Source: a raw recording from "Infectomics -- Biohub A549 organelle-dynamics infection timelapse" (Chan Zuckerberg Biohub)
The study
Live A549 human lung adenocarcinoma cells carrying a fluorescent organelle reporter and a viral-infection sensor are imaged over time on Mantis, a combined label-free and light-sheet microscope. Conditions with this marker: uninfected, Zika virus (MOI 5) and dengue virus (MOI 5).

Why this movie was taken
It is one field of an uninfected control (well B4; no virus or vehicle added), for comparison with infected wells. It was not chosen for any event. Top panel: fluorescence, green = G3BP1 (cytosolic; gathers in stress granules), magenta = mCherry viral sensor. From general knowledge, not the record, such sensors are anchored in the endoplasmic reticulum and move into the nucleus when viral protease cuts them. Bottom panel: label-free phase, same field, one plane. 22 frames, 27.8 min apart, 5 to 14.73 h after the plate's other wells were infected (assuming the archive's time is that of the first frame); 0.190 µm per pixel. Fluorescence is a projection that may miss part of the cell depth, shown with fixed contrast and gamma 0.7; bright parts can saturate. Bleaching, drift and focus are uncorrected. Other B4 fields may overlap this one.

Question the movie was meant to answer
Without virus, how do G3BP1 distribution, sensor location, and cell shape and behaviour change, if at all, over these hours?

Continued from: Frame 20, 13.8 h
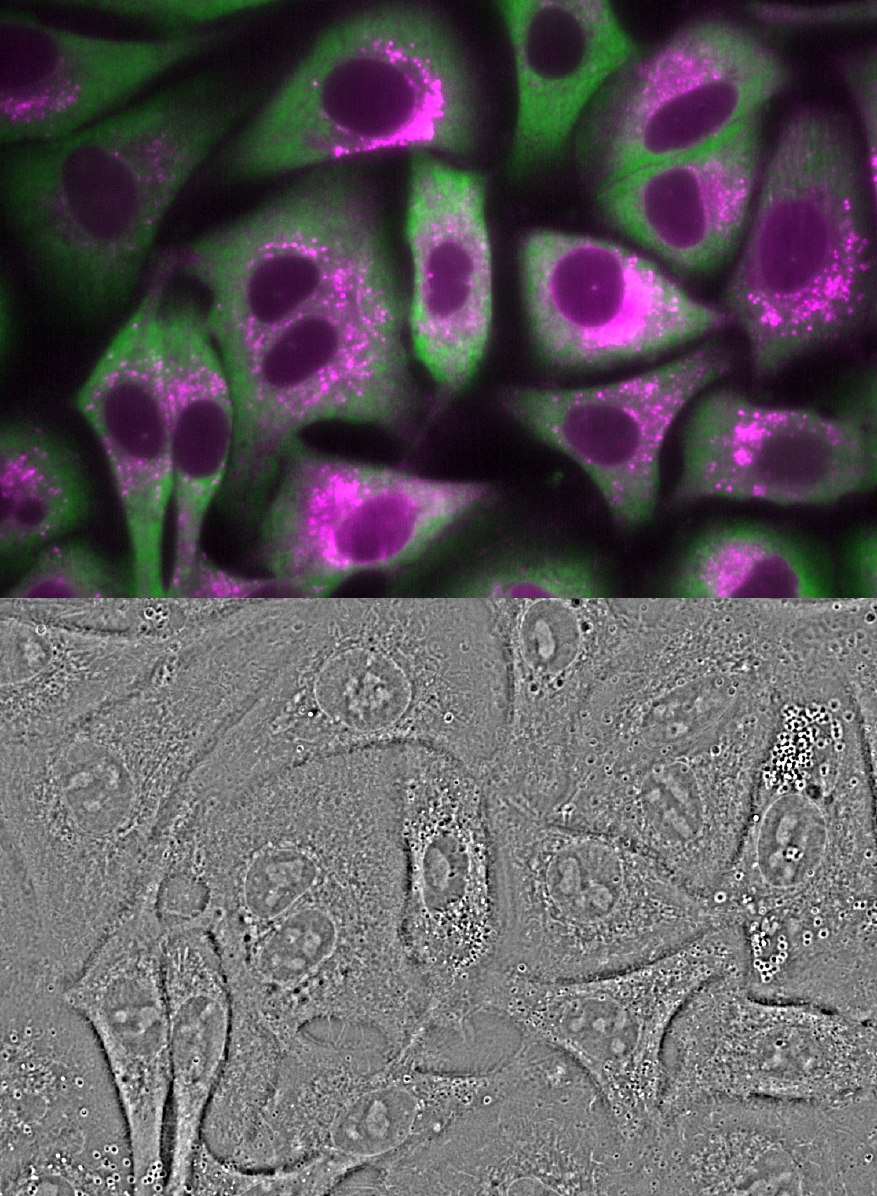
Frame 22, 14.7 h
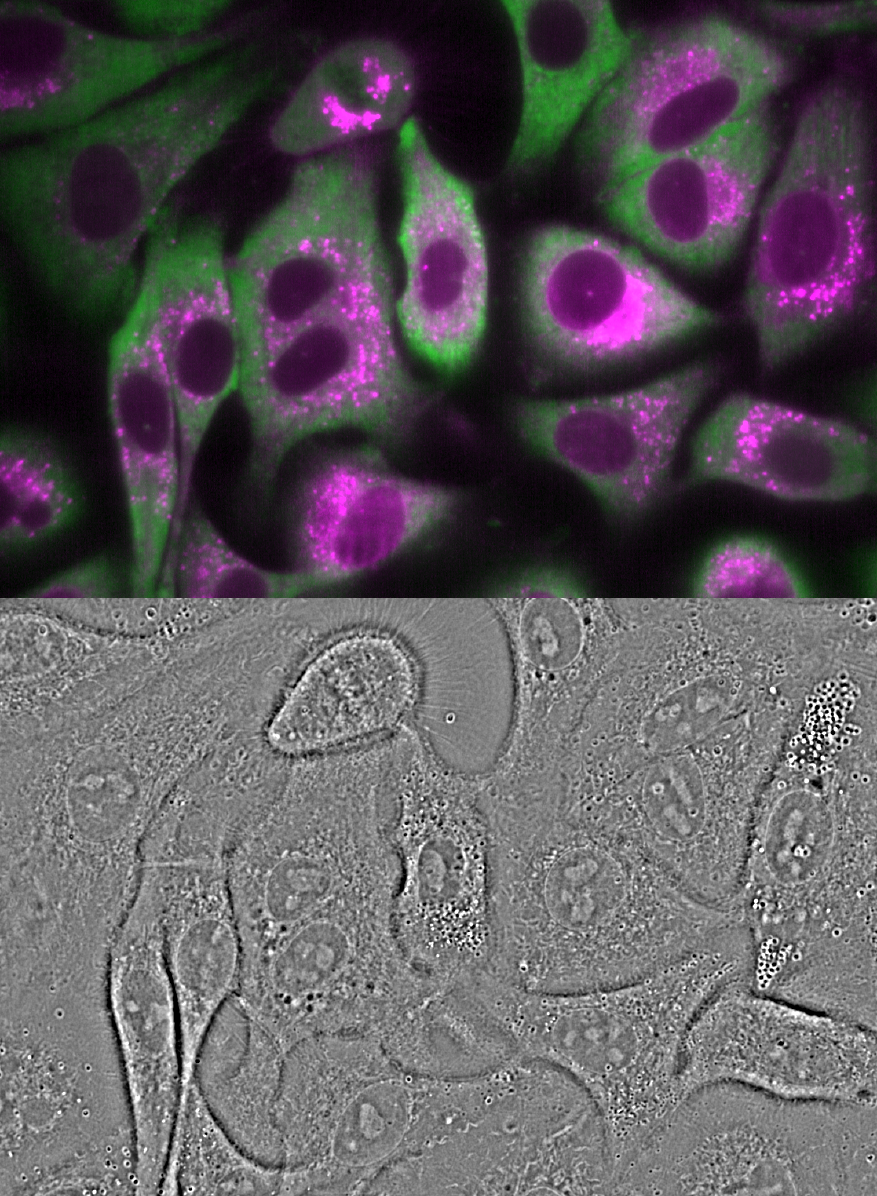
The puncta-rich upper cell enters mitosis, so proliferation continues to the movie's end. By 14.3 h it is still spread but its nucleoli have dispersed inside a faint nuclear outline, suggesting prophase; by 14.7 h it has rounded. It drops broad adhesions, leaving a fan of retraction fibres and bare space. Its clear nucleus gives way to an irregular sensor-poor region, probably condensed chromosomes, flanked by gathered puncta. G3BP1, almost absent from this nucleus at 14.3 h, now reaches well over half its cytoplasmic level there, while sensor in the same zone falls: the nuclear envelope has probably broken down, and this is the opposite of a cleavage signal. No blebs suggest apoptosis, but neither a plate nor a furrow is clear. G3BP1 is no brighter than before, although the cell has contracted, perhaps because its height exceeds the projected depth.

The small cell continues upward, its nucleus advancing roughly 15 µm and passing the nearly stationary nucleus of its elongated partner. Its front fills the rounded gap as another opens behind. The cap-bearing cell withdraws its tapered end and becomes compact; its relatively strong nuclear sensor was already present, is fairly even, and stays below the surrounding cytoplasm.

Without virus, cells divided and remodelled contacts over these hours without visible G3BP1 granules or convincing interphase sensor cleavage.

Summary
These untreated A549 cells form a loose, proliferating sheet in which protrusion, adhesion and probably actomyosin contraction continually rearrange shape and contacts. From 5.9 to 7.3 h, a small cell withdrew its lateral arm and drew out a long process, which thinned to a thread by 8.7 h. The thread shortened toward its far tip between about 11.5 and 12.4 h, and the cell then migrated nearly 40 µm up along the binucleate cell by 14.7 h. The binucleate cell itself moved its paired nuclei about 20 µm, mainly after 9.6 h. Another cell retracted at 8.2 h, was rounded and furrowed by 8.7 h, and gave two daughters with interphase nuclei by 10.1 h and no visible bridge by 11.0 h. A second cell was rounded at 7.8 h and probably two cells by 8.2 h, and a puncta-rich cell rounded, probably into mitosis, by 14.7 h. In interphase, G3BP1 stayed a smooth, nucleus-excluded cytosolic pool; in mitotic cells it entered the former nuclear zone without forming granules. The sensor stayed mainly in cytoplasmic haze and puncta, and was depleted from the chromosome zone in mitosis. In several migrating cells, puncta shifted toward the broad, active side.

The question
Partly answered. At this resolution, interphase G3BP1 did not visibly change beyond following cell shape: no granules appear at 5.0, 7.3, 10.1, 12.4 or 14.7 h, or during division at 8.7 h. Its entry into the chromosome zone at 7.8, 8.7 and 14.7 h fits nuclear envelope breakdown, and the daughters' nuclei largely excluded it again by 10.1 h. The sensor showed no convincing interphase nuclear gain. By contrast, in one dengue field of the same plate, nuclear sensor rose about threefold in two cells between 8.2 and 14.7 h, and bright G3BP1 dots appeared near the end. Cell shape and behaviour changed greatly here: cells spread, retracted, migrated and divided, with no clear death. The limits are one field, uncorrected bleaching, a drop in sensor background at 11.0 h that makes raw brightness unsafe to compare across it, puncta overlying nuclei, and possibly missed depth. Small granules or low-level cleavage cannot be excluded.

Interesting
1. The binucleate cell's nuclei turned as a pair by roughly 100°, a little over half of it after 10.1 h, while their midpoint moved about 20 µm, the cell narrowed and its small neighbour migrated past. They lay side by side at 5.0 and 7.3 h, and nearly end to end along the cell's length at 14.7 h. The rotation is clear; its cause, perhaps dynein or actin forces coupled to cell shape, is a guess. Test with centrosome labels and dynein or myosin inhibition.

2. Sensor puncta gathered beside the chromosome zone in early mitosis, at 8.2 h in the first division and at 14.7 h in the last, but were scattered into both lobes by cytokinesis at 8.7 h. In human cells, RAB5 endosomes cluster at spindle poles as mitosis begins and later disperse [PMC6163544]; whether these puncta follow that rule is unknown, with low confidence. Test with LAMP1, RAB5, tubulin and DNA labels in 3D, imaging every few minutes.

3. Refractile bodies in the vesicle-packed cell left one flank, gathered at both ends by 7.3 h, partly returned by 12.4 h, and again lay mostly at the ends at 14.7 h. Redistribution is clear; lipid droplets versus lamellar bodies is not. Test with BODIPY, ABCA3 or LAMP1 labelling, and nocodazole.

